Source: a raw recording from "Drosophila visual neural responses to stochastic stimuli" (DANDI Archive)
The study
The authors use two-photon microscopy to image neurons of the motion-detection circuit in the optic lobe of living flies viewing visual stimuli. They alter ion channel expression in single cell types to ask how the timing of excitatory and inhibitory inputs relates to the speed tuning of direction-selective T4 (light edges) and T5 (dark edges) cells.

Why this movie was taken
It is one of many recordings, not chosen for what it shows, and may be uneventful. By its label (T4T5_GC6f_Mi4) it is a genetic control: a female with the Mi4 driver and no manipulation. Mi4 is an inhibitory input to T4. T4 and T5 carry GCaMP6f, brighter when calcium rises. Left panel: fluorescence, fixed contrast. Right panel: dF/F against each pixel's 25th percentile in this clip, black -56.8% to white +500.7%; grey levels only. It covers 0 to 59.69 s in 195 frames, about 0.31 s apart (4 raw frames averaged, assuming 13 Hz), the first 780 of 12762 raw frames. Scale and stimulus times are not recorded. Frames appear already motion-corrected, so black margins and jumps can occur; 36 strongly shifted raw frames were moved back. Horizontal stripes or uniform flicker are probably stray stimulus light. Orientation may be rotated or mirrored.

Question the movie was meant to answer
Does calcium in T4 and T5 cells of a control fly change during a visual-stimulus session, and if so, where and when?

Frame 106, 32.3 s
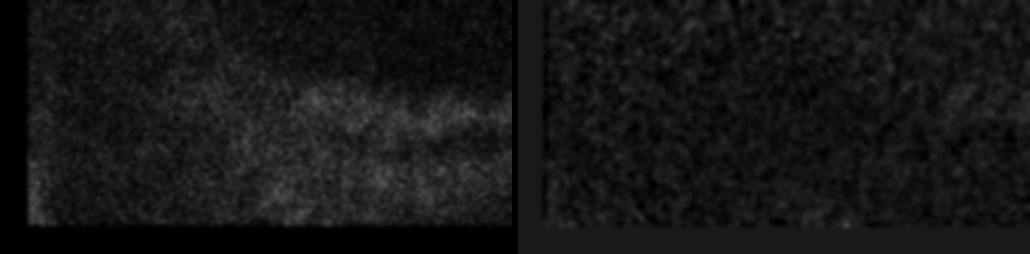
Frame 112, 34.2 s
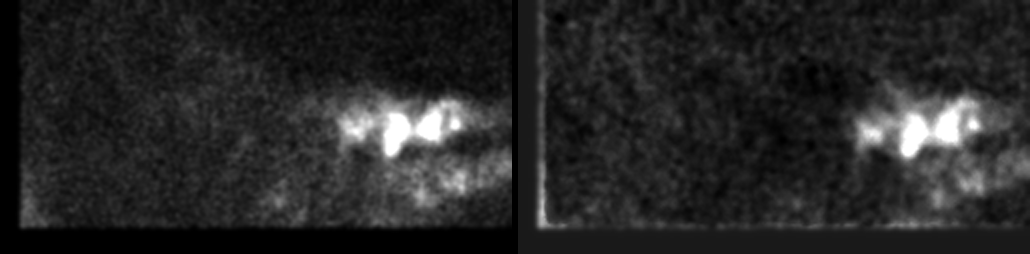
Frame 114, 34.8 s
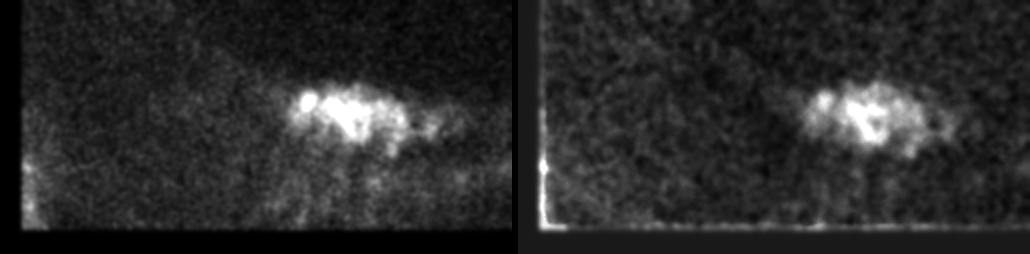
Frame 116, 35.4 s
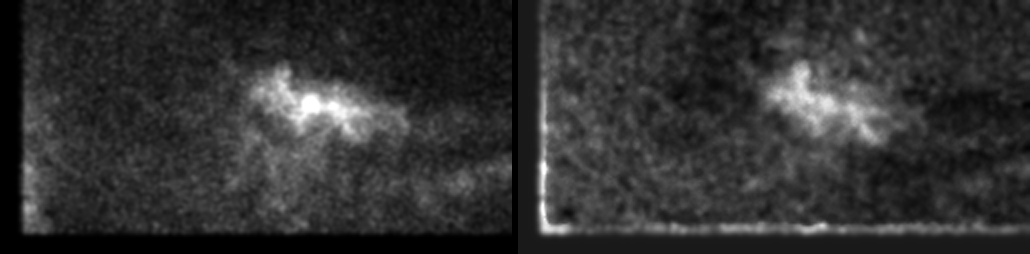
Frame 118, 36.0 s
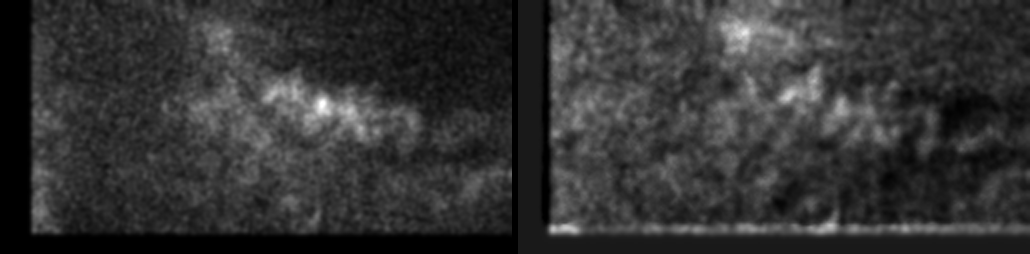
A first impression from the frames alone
Both bands respond when the inward wave begins, and only the upper band keeps responding. At 33.8 s T4/T5 neurites at the outer ends of both bands are clearly active. By 34.2 s the lower band is weaker, and by 34.8 s it has lost most of its rise, while the upper band's response grows and travels inward. If the bands are layers with opposing preferences, the split would mean that direction selectivity appears only after the first few hundred milliseconds. In established models, inhibition and offset inputs (Mi4 among them for T4) need an earlier position of the edge to act. A light edge that appears inside a receptive field has no such history, so its first response could be non-directional. This link is inference. The dimmer fourth wave starts in the upper band only (46.2 s), so the effect may be limited to light edges or hidden by weak signal.

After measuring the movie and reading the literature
Both layers answer where the bright sweep begins
In one sweep in one fly, a bright edge made two layers of motion-sensing nerve endings light up together where the wave began, while further along mainly one did; five other flies showed no consistent sign that the start of an edge is special.

First, what fails. The reader's idea, that selectivity is missing where an edge first appears, was scored in the five other movies: bright edges gave the larger non-preferred response on the entry side in 5 of 10 comparisons, dark edges in 4 of 7. Stimulus times are not stored, and this clip holds one sweep per condition, so the cause cannot be tested directly.

What is seen is real but narrow. Two bands of T4/T5 neurites lie one above the other. Stray light rises and falls twice, with two calcium waves outward (bright, dark) and two inward (bright, dark). That these are sweeping edges and the bands are lobula plate layers is inference. In the bright inward wave, both bands brighten at the outer end from frame 110; in frame 111 the upper rises 929 units, the lower 650, and the gap between them only 66. Further in, the upper reaches 1,200-1,360 and the lower falls to 130-210. This is 1 of 1 bright inward waves; the dark inward wave does not show it.

The reader's wording in time needs correcting. At one place the bands rise and fall together. The lower band seems to drop out because the wave moves inward and continues mainly in the upper band. The change is along the tissue, and frames 0.31 s apart cannot show a split within 300 ms.

Comparing the same lower-band pixels across waves, the inward/outward ratio for bright edges runs from about 0.2-0.4 inside to 0.8-1.3 outside; for dark edges it stays at 0.11-0.34. Gap subtraction, box shifts and integration keep the gradient. Processing could have exaggerated it: at the outer end the outward bright wave lost 5-6 frames to margins and was partly saturated, which would raise the ratio. It could not create the two separate peaks in frame 111. Averaging four raw frames may hide fast order, and the clip is the first minute of about 16. Saturation also makes the upper band's bright ratios unreliable, so I no longer lean on them.

The outer end plausibly views the screen border, which favours the reader's idea. Published T4 cells respond to isolated pulses but barely to long bars or full-field flashes, which does not. I favour local mixing or uneven tuning (about 50%) over edge entry (about 25%), trial variability or movement (about 20%) and scatter (about 5%). The mixing view has its own difficulty: the same pixels are well tuned to dark edges. The source paper could not be opened. Averaging all repeats with stimulus times would settle it.

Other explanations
Edge-entry response lacking prior inhibition (the reader's idea), about 25%. For: the outer response coincides with the first jump in stray light (frame 110), and outward waves reach this end as the light change finishes (frames 49, 88), so it plausibly views the screen border; non-preferred bright responses decline along the edge's path in both bands of this fly (upper partly saturated). Against: absent for the dark edge; 5 of 10 in other flies; published long bars and full-field flashes give little T4 response. 
Single-trial variability, fly movement or shift of plane, about 20%. For: one trial per condition; large corrected jumps and lost frames in the bright outward wave used for comparison; bottom margin drifts 223 to 237 px in frames 110-117. Against: the lower outer rise itself is 30 or more baseline SDs with small local shifts. 
Scatter or displacement from the upper band, about 5%. Against: dim gap, two peaks, ratios unchanged by gap subtraction. 
Selectivity building up over a few hundred milliseconds in the same cells: not supported by the equal time courses, but 0.31 s frames and GCaMP6f could hide it.

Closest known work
Nearest: PMC4978522 (opened), Haag 2016: single T4 cells respond to isolated light pulses, and a preceding pulse on one side suppresses the later response. Same: a first stimulus with no history can drive T4 without direction. Differs: single-column pulses; it reports 180-degree-long bars give almost undetectable flash responses, which weakens the link to long edges. Left as new: only a possible place-dependent loss of selectivity for bright edges, in one fly. 
PMC5582866 (opened), Haag 2017: the same for all T4 and T5 subtypes; would predict the effect for dark edges too, not seen here. 
PMC13211874 (opened): control T4/T5 hardly respond to full-field flashes; blocking C2 or C3 releases T4 responses to light onset in all layers. Differs: unmanipulated fly and moving edge here. 
PMC5047565 (opened): T4/T5 terminals in lobula plate layers answer the four cardinal directions, with location-dependent patterns for diagonals. Same: layers. Differs: gratings, no edge entry.

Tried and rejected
Scatter from the upper band (rejected). Lower band fading earlier than the upper at a fixed place (rejected). General absence of dark-edge signal at the outer end (rejected: 413 outward, 71 inward). Entry effect in other flies (tested, at chance; this score includes all pixels, not only clean bands, so it is insensitive to small effects, though it does give 2 of 2 for bright edges in the main movie). Upper-band mid-plane non-selectivity as strong evidence (dropped: saturation). Stray light as exact edge-entry time: only approximate, since the 10% point for wave 3 is frame 111 here and 104-108 elsewhere.

